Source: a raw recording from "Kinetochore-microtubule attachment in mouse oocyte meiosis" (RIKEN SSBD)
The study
The authors ask how the stability of kinetochore-microtubule attachments is controlled in meiosis I in mouse oocytes, looking at Aurora B/C kinase, the phosphatase PP2A and chromosome stretching.

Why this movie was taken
It is one of a set of recordings of oocytes expressing different PP2A regulatory subunits (B56, B55 or PR72), each fused to three mEGFPs, apparently to compare where they are found. This oocyte expresses B56 (subunit identity from the folder and file names; isoform not given). No drug or other treatment is mentioned. Left panel: confocal fluorescence, maximum projection of 17 planes 1.5 µm apart; green, 3mEGFP-B56; magenta, H2B-mCherry (chromosomes). Right panel: transmitted light, middle plane only. Each field is about 30 µm wide, 0.068 µm per pixel. 66 frames, about 15 min apart, 0 to 976 min from the start of the recording; the stage at the first frame is not recorded. Whole-field jumps are probably the microscope re-centring on the chromosomes. Images are smoothed, gamma 0.8, with one fixed contrast per channel, so weak signal may be mostly background; bleaching is uncorrected. Two frames are missing and black. The projection hides depth.

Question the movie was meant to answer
Where is the B56 fusion in the oocyte relative to the chromosomes, and does this change during the recording?

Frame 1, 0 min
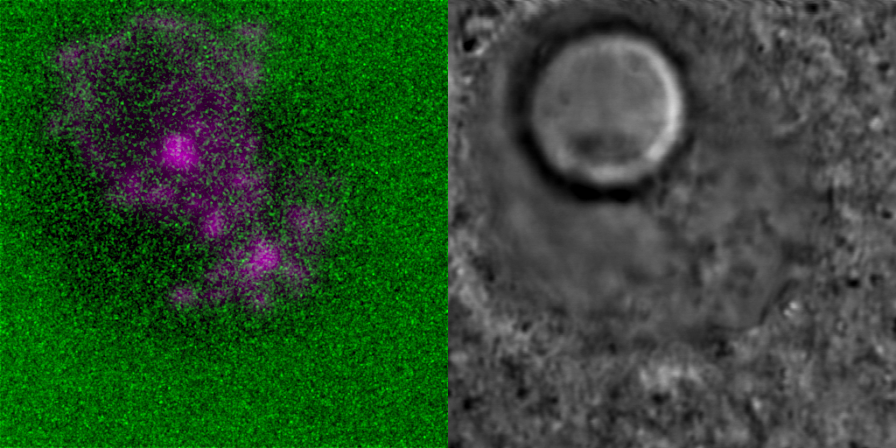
This is a fully grown mouse oocyte in prophase I, with its germinal vesicle still intact; whether it has already been released from arrest cannot be told yet. The transmitted-light plane shows a smooth germinal vesicle more than 20 µm across, set in granular cytoplasm, with one large, round nucleolus about 10 µm wide. H2B-mCherry shows chromatin partly surrounding the nucleolus and extending across the nucleoplasm in a loose network. Its brighter clumps are probably clustered pericentromeric heterochromatin. No separate condensed bivalents are visible.

When an oocyte resumes meiosis, rising Cdk1 activity breaks down the nuclear envelope, chromosomes condense, and a spindle without centrosomes forms around them. Kinetochores then capture microtubules, often incorrectly at first. In other work, Aurora B/C phosphorylates kinetochore proteins and destabilizes these attachments, while PP2A opposes it. B56 subunits direct PP2A to kinetochores and centromeres, partly through BubR1 and shugoshin. This recording asks where 3mEGFP-B56 goes relative to the chromosomes.

For now, B56 is mainly cytoplasmic: its signal fills the area around the germinal vesicle and falls sharply within it, with no foci on the chromatin clumps. The intact envelope probably keeps the fusion out. The sparse signal over the nucleus could be noise or cytoplasm projected from above and below, so a small nuclear pool cannot be excluded.

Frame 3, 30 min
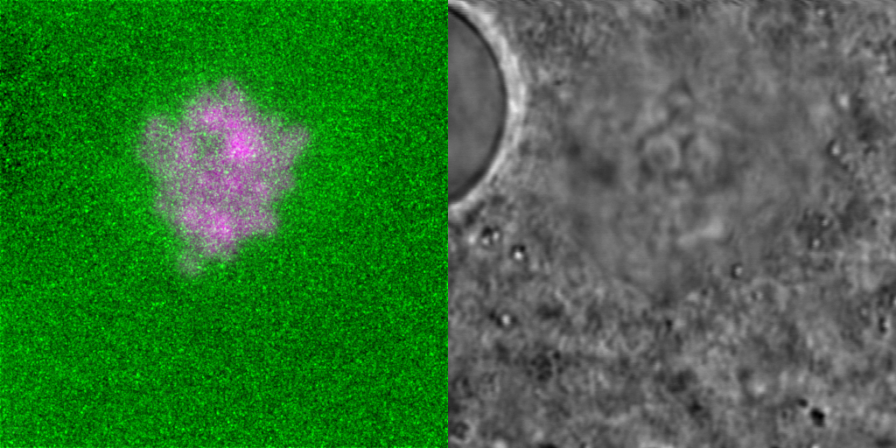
The oocyte has resumed meiosis: its germinal vesicle broke down between 15 and 30 min. At 15 min the vesicle outline and nucleolus were still visible, but both are now gone from the transmitted-light plane, leaving a granule-poor zone around the chromosomes. In other work, Cdk1 drives this step by phosphorylating lamins, nuclear pores and nucleolar proteins. Breakdown this soon means the oocyte had probably been released from arrest before the recording began.

The chromatin has gathered from a network spanning about 20 µm into a lumpy mass about 12 by 13 µm. Condensation and inward pulling by actin or early microtubules could both contribute, but neither filament is labelled. Individual bivalents are not resolved.

With the barrier gone, B56 has filled the former nuclear space and is roughly 15% brighter over the chromosomes and within about 2 µm of them than a few micrometres away. This halo could be transient recruitment, or simply less space taken up by organelles there. No kinetochore-like foci stand out. The large round body at the edge, already partly visible at 15 min alongside the nucleolus, is probably an injection oil droplet.

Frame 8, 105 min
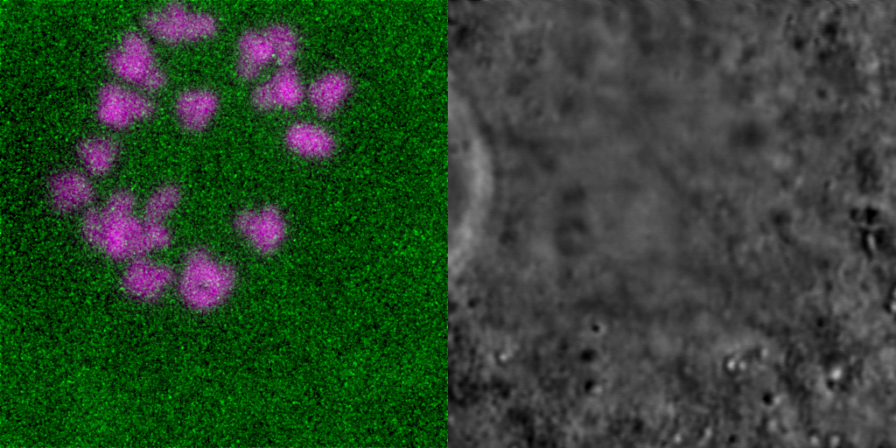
The oocyte has gone from a condensed chromosome mass to early prometaphase. The chromatin first tightens into thick lobes until 60 min. It then separates abruptly by 75 min into compact bodies, probably the bivalents; fewer than the expected 20 are countable because some overlap or lie near the field edge. By 105 min they have moved outward into a ring about 22 by 17 µm with a nearly empty centre.

In other mouse oocytes, a growing ball of microtubules pushes chromosomes onto its surface, helped by chromokinesins, before bipolarity and most stable end-on attachments. That probably explains this ring, although microtubules are unlabelled.

B56 stays diffuse, including inside the ring, with no convincing kinetochore foci. Its signal drops by about a third between 90 and 105 min together with transmitted light, while H2B-mCherry hardly changes, so weaker illumination is more likely than protein loss.

A smooth rim reappears around the chromosomes at 45 and 60 min, so envelope remnants or a nuclear-space boundary persisted beyond the breakdown noted at 30 min.

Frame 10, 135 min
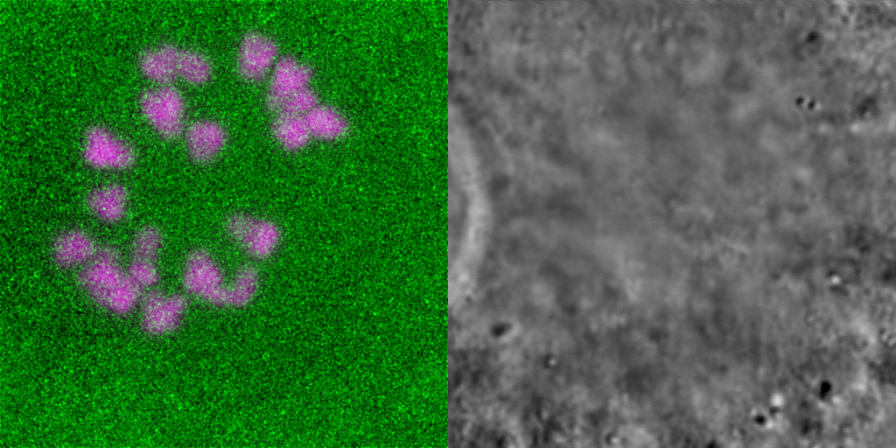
The oocyte remains in early prometaphase, with its bivalents still held in a ring of about 22 by 16 µm around a largely empty centre. They shuffle locally rather than congress: most keep their neighbours, while a separate bivalent on one side joins the nearby group by 120 min, and this group is packed differently again at 135 min. A gap remains in the ring on that same side. Bent and two-lobed shapes, including a curved body clear at 120 min, fit bivalents turning or separating from overlapping neighbours; projection prevents telling these apart. Unstable, mostly lateral microtubule contacts probably allow such movement, but no spindle axis or metaphase plate has appeared.

B56 remains diffuse through the cytoplasm and the ring's interior, with no foci recurring at consistent sites on the bivalents. Its signal brightens across the field at 135 min together with transmitted light, while H2B-mCherry stays nearly constant. A fluctuation in illumination therefore explains most of the earlier dimming better than bleaching or protein loss, and the rise does not indicate recruitment to chromosomes.

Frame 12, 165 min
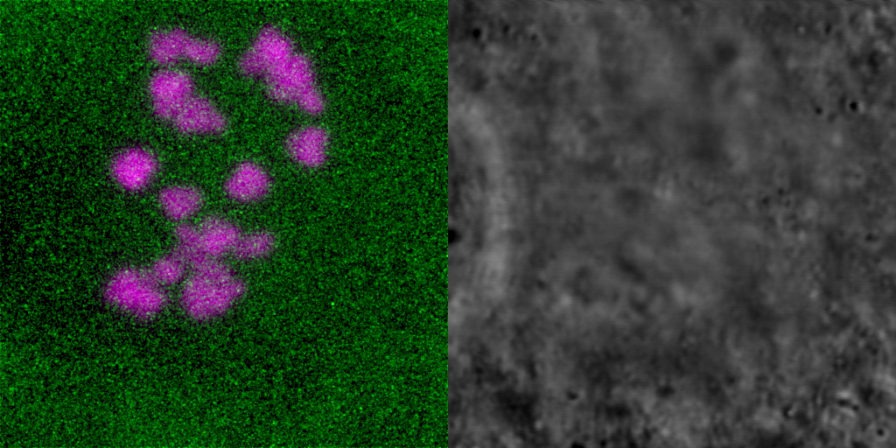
The oocyte is beginning to reorganize its ring of bivalents into a narrower, elongated array. The already oval array goes from about 22 by 16 µm at 135 min to 22 by 14 µm by 165 min, so it narrows a little without getting longer. Two bivalents from opposite sides approach across the formerly empty centre by 165 min, and the group at one end packs more tightly. In other mouse oocytes, chromosomes gather into a belt around the microtubule ball as it elongates. This could be the start of that step, but a tilting ring would look similar in projection. There is still no aligned plate, and spindle polarity cannot be read without labelled microtubules.

B56 remains diffuse, without repeatable foci on the bivalents. Its signal dims again with transmitted light, but H2B-mCherry does not fade to match. This again points to illumination, and is no evidence that B56 is lost or relocated.

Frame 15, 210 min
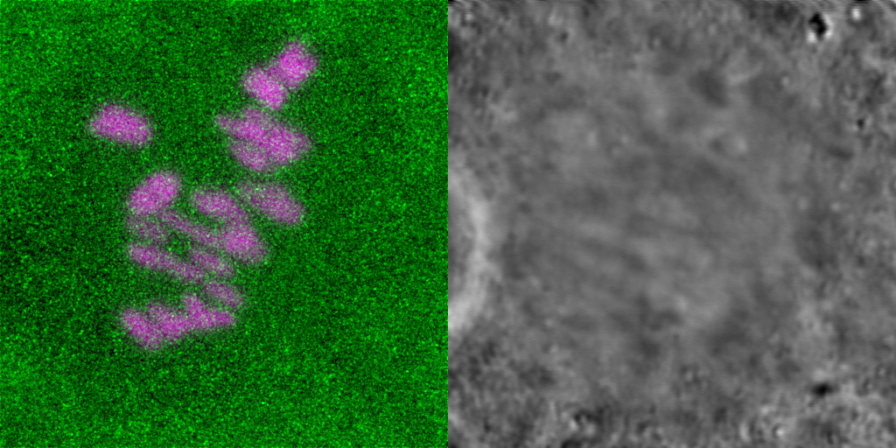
The oocyte has moved from shuffling its bivalents to stretching them along a common axis, which suggests its spindle is now bipolar. The chromosomes narrow into a slanted band about 23 by 12 µm by 180 min and 24 by 11 µm by 195 min. At 195 min many bodies are still rounded or overlapping, but by 210 min most are elongated and nearly parallel, lying across the band. Faint striations in the granule-poor zone of the transmitted-light plane run roughly the same way, and are probably spindle fibres. This supports the earlier belt interpretation; a tilting ring alone would not align the bivalents.

Opposing pulls on homologous kinetochores probably cause the stretching, but alignment does not show that attachments are correct or stable. Congression is incomplete: the band is ragged, and one bivalent lies well out toward a presumed pole at 210 min.

B56 brightens again with transmitted light but remains diffuse; bright specks over the bivalents do not mark consistent ends or centres, so kinetochore recruitment is not established.

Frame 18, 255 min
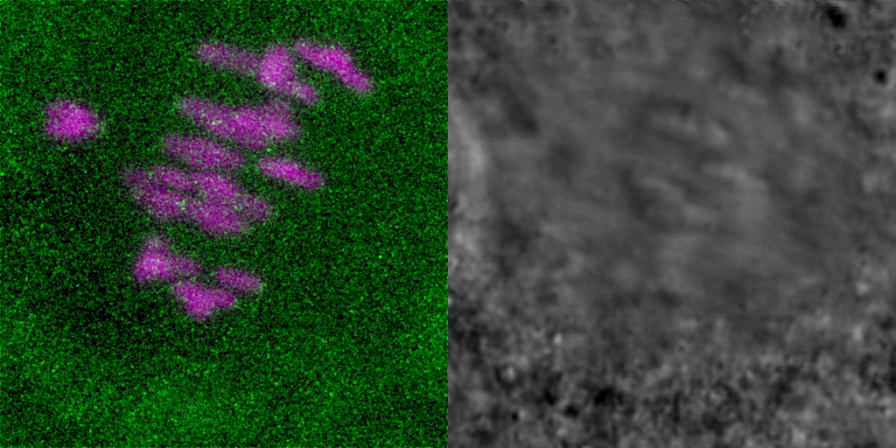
The spindle is pulling more bivalents into line, but biorientation is still incomplete. A rounded bivalent beside the band at 225 min has no separate counterpart by 240 min, so it has probably joined and stretched. Most of the band is then slender and parallel, along striations in the transmitted light. This fits homologous kinetochores pulled toward opposite poles while chiasmata hold them together.

The outlying bivalent does not congress: it shifts about 3 µm outward by 225 min, then stays 11-12 µm from the band's centre, compact and changing shape. It probably lacks balanced tension, for instance with both homologues attached to one pole. The end group of the band also rearranges into irregular bodies by 255 min, through turning or separation of overlapping bivalents.

B56 dims with transmitted light, but now unevenly: it is weaker across the spindle zone than in adjacent granular cytoplasm, suggesting partial exclusion. Until 240 min its specks are no denser on bivalents than elsewhere, but at 255 min they are about twice as dense there as in the cytoplasm. This is a first hint of recruitment, not yet tied to paired kinetochore sites.

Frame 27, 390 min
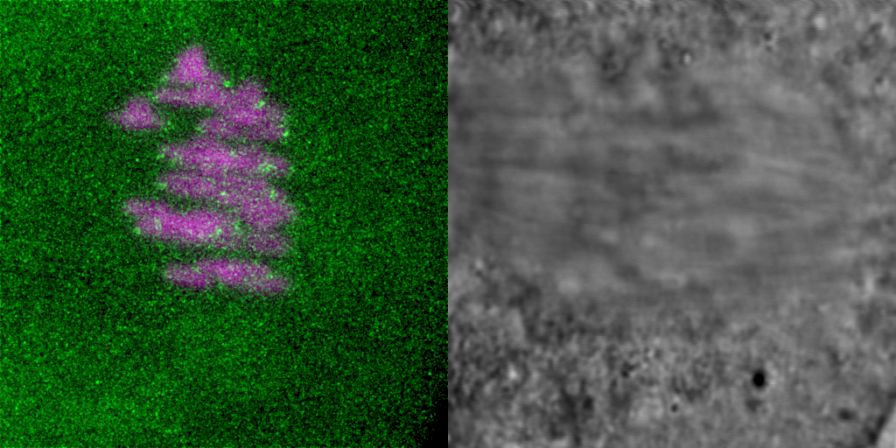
The spindle is completing congression while B56 becomes detectable at kinetochores. The outlier of 255 min is no longer visible at 270 min, so it has probably joined the band, unless it left the imaged depth. At 285 min a compact bivalent instead lies about 11 µm out on the opposite side; it is still there at 300 min, nears the band by 315 min and is no longer separate by 330 min. Either one bivalent passed through the band from pole to pole in about 30 min, or a second one lost balanced attachment. The band shortens to about 17 µm and sits across dense, nearly parallel striations, as in a bipolar metaphase I spindle. One compact body still lies just beside it at 345 and 390 min, so alignment remains imperfect.

B56 foci are present on the bivalents in every frame from 270 min, two to three or more times denser there than in the cytoplasm. At 270 min a bright cluster sits at pole-facing tips, where telocentric mouse chromosomes carry kinetochores, and by 345-390 min many tips are marked, though many still lack a focus. PP2A-B56 there would probably counter Aurora B/C and stabilize attachments, although neither activity is measured. Overlapping projected tips could explain foci inside the band.

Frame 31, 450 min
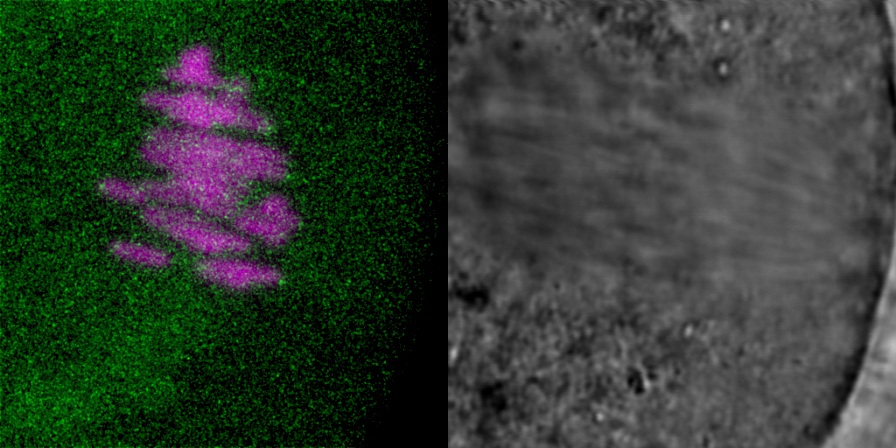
The oocyte remains in metaphase I while its spindle moves toward the cortex. The chromosome band stays about 16-17 µm long, with most bivalents still stretched along the striations, but the cell edge comes a few micrometres nearer one pole. In other mouse oocytes, actin drives this off-centre migration, preparing for a small polar body; actin is unlabelled here.

Alignment is still being adjusted. The compact outlier of 390 min has joined the band by 405 min, while a rounded body appears on the cortex-facing side at 420 min and persists. It may be a bivalent that has turned or lost balanced tension. At the band's end, a small body repeatedly gaps from and nears its in-line neighbour, so this is not evidence of anaphase.

B56 still marks some bivalent tips, clearly at 435 min, but its foci and cytoplasmic signal weaken at 405, 420 and 450 min, when transmitted light also dims. This therefore does not show kinetochore loss of B56.

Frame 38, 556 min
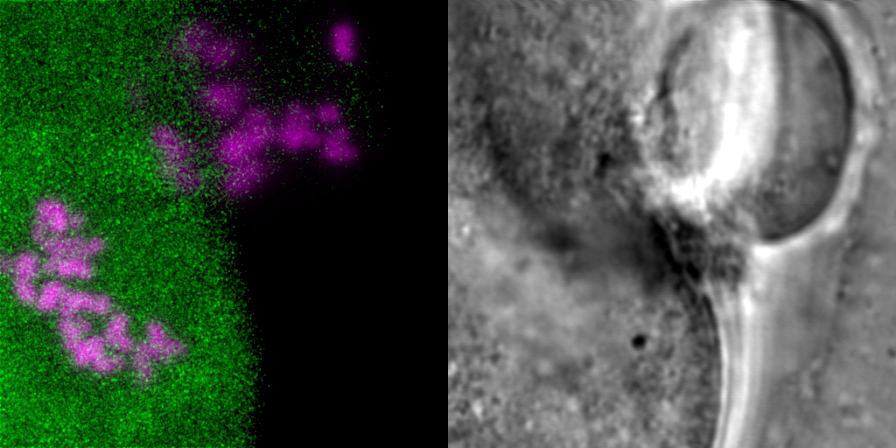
The oocyte has completed its first division and extruded a polar body. Between 450 and 465 min its bivalents split into two sets whose centres lie at least 18 µm apart, one inside a cortical bulge. The rounded body of 450 min leaves no visible laggard, though the inner set is partly out of view. In other oocytes, APC/C activates separase, which cleaves arm cohesin and frees homologues while sister centromeres stay joined.

By 480 min a furrow separates the polar body, whose chromosomes lie against its outer cortex. It then rounds to about 16 µm by 541 min as its chromosomes loop, then scatter.

At 556 min both sets remain condensed, with no visible nuclei, consistent with direct entry into meiosis II. The oocyte's set, probably dyads, forms an irregular, unaligned band.

B56 enters both cells, but its chromosomal foci are lost at anaphase and none returns by 556 min. In other mouse oocytes, most Sgo2, which brings PP2A to pericentromeres, is also displaced at meiosis I exit (PMC12436617). A faint centromeric pool hidden by cytoplasmic glare cannot be excluded. Weaker polar-body signal may reflect depth or thickness.

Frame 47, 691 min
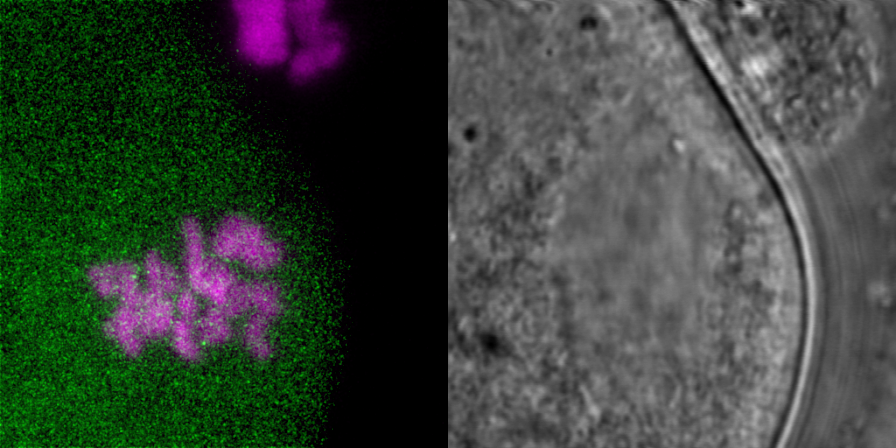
The oocyte is assembling its second meiotic spindle and bringing its dyads toward a metaphase II plate. Between 556 and 571 min, the irregular band opens into separate compact bodies spread over about 13 µm; about 18-20 can be counted by 586 min, in keeping with the expected 20 dyads. They remain dispersed through 646 min. A flat plate seen face-on could look similar, but at 661 min clear striations, probably spindle fibres, run in the image plane while chromosomes still spread about 14 µm along them. By 691 min they have gathered into a ragged band about 13 by 10 µm, lying across fainter striations. This is probably partial congression as sister kinetochores biorient, though rotation may contribute. The spindle axis runs roughly parallel to the nearby cortex, as in other mouse eggs at metaphase II.

The polar body's scattered chromosomes clump into a dense, lobed mass, which cannot distinguish aggregation from degeneration.

B56 is still mostly cytoplasmic, but from 661 min its signal over the dyads exceeds the cytoplasm around them by roughly 15-25%, against less than 10% before. This may be the start of recruitment; the few specks at 691 min do not yet mark centromeres. Its dimming after 646 min does not establish protein loss.

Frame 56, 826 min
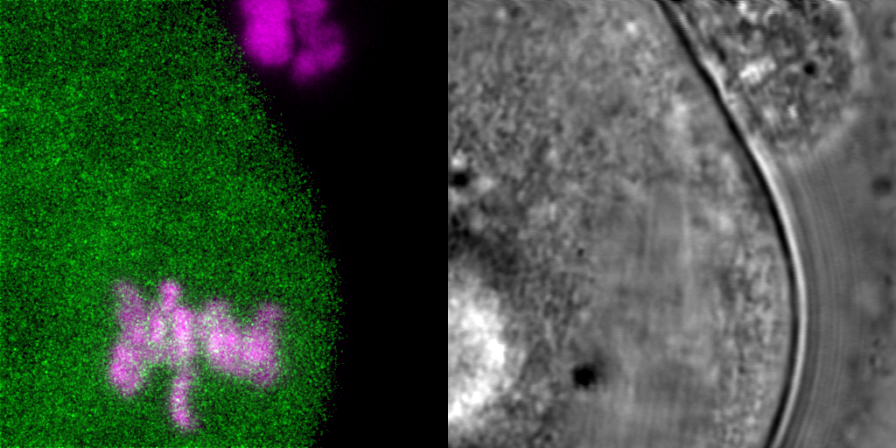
The oocyte has formed a fairly compact metaphase II plate and appears to be holding there. By 721 min its dyads line up as slender, roughly parallel bodies across the spindle striations, which supports congression over rotation alone. The band reshuffles without separating and is now about 12 by 7 µm, excluding one thin protruding body. Similar projections come and go, so they may be chromosome arms pushed poleward or dyads making brief excursions. Over 100 min without anaphase fits the arrest of unfertilized mouse eggs, where Mos-MAPK and Emi2 restrain APC/C; neither is measured here.

The chromosomes shift a net 3 µm or so from the polar body while staying beneath the cortex. The bright body entering the cytoplasm from 811 min is probably an oil droplet, not a nucleus.

B56 is now gathering on the plate: its signal there goes from about 1.2 times the surrounding cytoplasm at 721 min to about 1.4 times at 826 min. It is strongest mid-band, in a strip about 3-4 µm deep where sister centromeres should sit. Polar-body chromatin, comparably bright in H2B-mCherry, shows no such signal, so bleed-through is not the cause. Paired foci are not resolved, but a centromeric pool is the likeliest reading.

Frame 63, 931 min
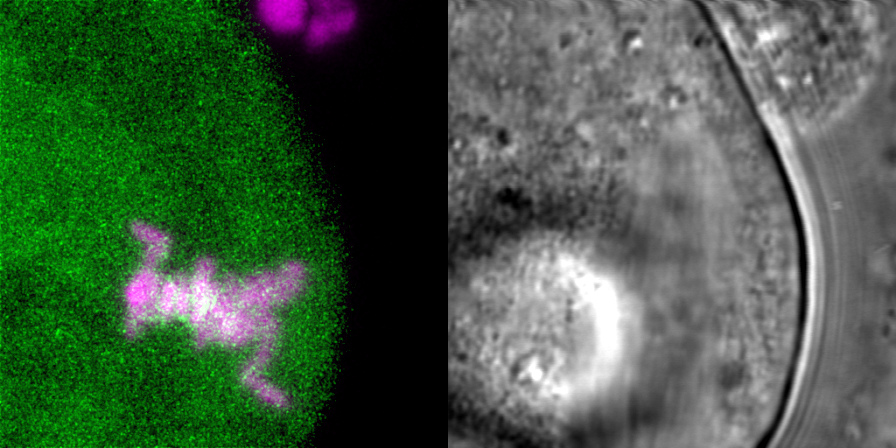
The oocyte is still holding at metaphase II, but its plate is dynamic. One chromosome separates slightly on the polar-body side of the band at 841 min, lies about 3 µm clear at 856 min, and is no longer separate at 871 min, so it has probably rejoined. This shows that at least some of the earlier projections were chromosomes making excursions, probably dyads briefly losing balanced attachment. A prematurely separated chromatid cannot be ruled out. On the opposite side, a thin, bent projection persists from 856 to 931 min while linked to the band, which could be a trailing arm or a poorly aligned dyad. Neither event is anaphase: the band never splits into two sets, in keeping with continued arrest.

B56 keeps building up on the plate, from about 1.4 times the surrounding cytoplasm at 841 min to about 1.6 times at 931 min, while the cytoplasm itself does not brighten. It is concentrated mid-band, in a strip narrower than the chromatin, and is weaker on the outer projections. This fits a growing centromeric pool: in other mouse eggs at metaphase II, Sgol2 lies between sister kinetochores (PMC8013787). Paired foci remain unresolved.

The probable oil droplet reaches the chromosomes' side of the cytoplasm; projection cannot show whether it presses on the spindle.

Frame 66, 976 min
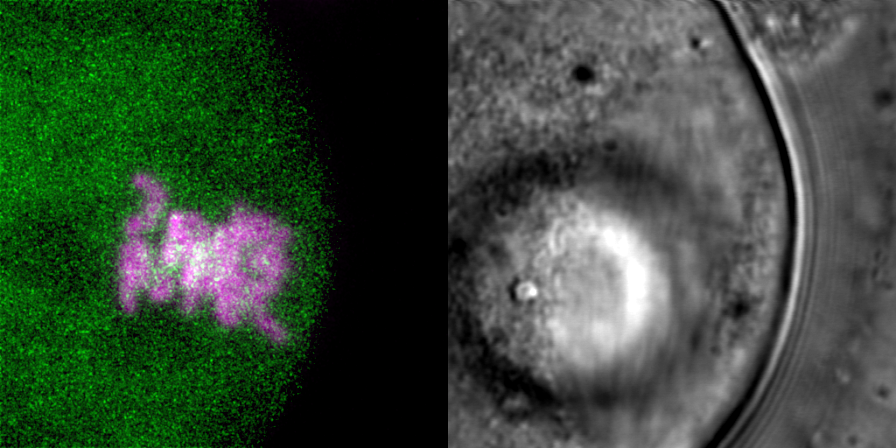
The oocyte is still at metaphase II when the recording ends, about 510 min after its first division, with no second anaphase. The plate remains about 12 µm long, but its cortex-facing half broadens to about 8 µm by 976 min and partly opens into a ring. Because dyads encircle the spindle axis, local tilting could produce this shape, but looser alignment is also possible. The long projection on the side away from the polar body persists through 961 min, then shortens abruptly. Either its dyad or arm was drawn in, or it turned in depth. A projection toward the polar body remains, so alignment is imperfect.

B56 reaches its strongest chromosomal enrichment of the recording: about 1.65 times the surrounding cytoplasm at 961 min, and still clear at 976 min although illumination drops. It stays concentrated mid-plate, in a strip narrower than the chromatin, which favours a centromeric pool over general chromatin binding, but paired foci are not resolved. In other mouse oocytes, Sgo2 returns to pericentromeres at high levels on the way into metaphase II (PMC12436617), and could recruit B56 in the same way. B56 thus marks chromosomes in two phases: as tip foci in metaphase I, and as this mid-plate pool in meiosis II.

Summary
This oocyte goes from prophase I to metaphase II. Its germinal vesicle breaks down between 15 and 30 min, and its chromatin condenses. By 75 to 105 min separate bivalents form a ring, probably pushed outward by an unlabelled microtubule ball. The ring narrows into a belt, and by 210 min most bivalents stretch along one axis, as expected when a bipolar spindle pulls homologues apart while chiasmata hold them together. Congression takes hours, with one or more outliers until about 315 min and smaller misalignments later. Homologues separate between 450 and 465 min, about seven hours after breakdown, and one set enters a polar body. The oocyte's set stays condensed, with about 18-20 bodies countable, gathers on a second spindle by 691 to 721 min, and holds at metaphase II until 976 min.

In other work, Aurora B/C destabilizes kinetochore-microtubule attachments and PP2A-B56 opposes it (PMC7072534). Local B56 enrichment as bivalents come under tension would fit that balance, but neither activity was measured.

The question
Largely answered. B56 is mostly kept out of the germinal vesicle (0 min) and enters the nuclear space after breakdown (30 min). It is then diffuse, without repeatable foci on bivalents, until 240 min. From 255-270 min foci are consistently two to three or more times denser on bivalents than in cytoplasm, many at pole-facing tips, so B56 probably becomes detectable at kinetochores during congression. Many tips lack a focus, and no kinetochore marker confirms the site. The foci are lost at anaphase I. In meiosis II, B56 returns: its plate signal rises from about 1.2 times the cytoplasm at 721 min to about 1.65 times at 961 min, concentrated mid-plate, with none on polar-body chromatin. A centromeric pool is the likeliest reading. It is not resolved here, but another B56 oocyte of the set shows discrete B56 foci at dyad ends; one more shows a clear rise and a third only a weak one. One B55 and one PR72 oocyte show no comparable foci or steady build-up. Illumination changes, cytoplasmic background and projection make these ratios approximate.

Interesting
1. B56 foci become visible about 45-60 min after most bivalents stretch (210 versus 255-270 min). Recruitment might follow tension, or simply build with time. Confidence is low: early foci may be too faint, and another B56 oocyte already shows foci on bivalents that are not clearly stretched. Measuring B56 against a kinetochore marker, with and without microtubule depolymerization, would test whether time or tension matters.

2. An outlying bivalent lies on one side of the band at 255 min; none is visible at 270 min, and one lies on the other side at 285-300 min. It may have crossed as a wrong attachment was corrected, or a second bivalent may have left the band. The positions are clear; identity is uncertain. Faster three-dimensional tracking of labelled kinetochores, with and without Aurora B/C inhibition, would distinguish these.

3. B56 builds up on the metaphase II plate for about four hours, past its metaphase I level. Confidence is high that it accumulates, moderate that it is centromeric. In other mouse oocytes Sgo2 returns to pericentromeres in metaphase II (PMC12436617); depleting it would test whether it brings B56. During this hold a chromosome leaves the plate by about 3 µm and probably rejoins (841 to 871 min), although attachments are reported to be stable in other metaphase II eggs (PMC6680117); a separated chromatid is possible, and centromere labelling could count sisters.

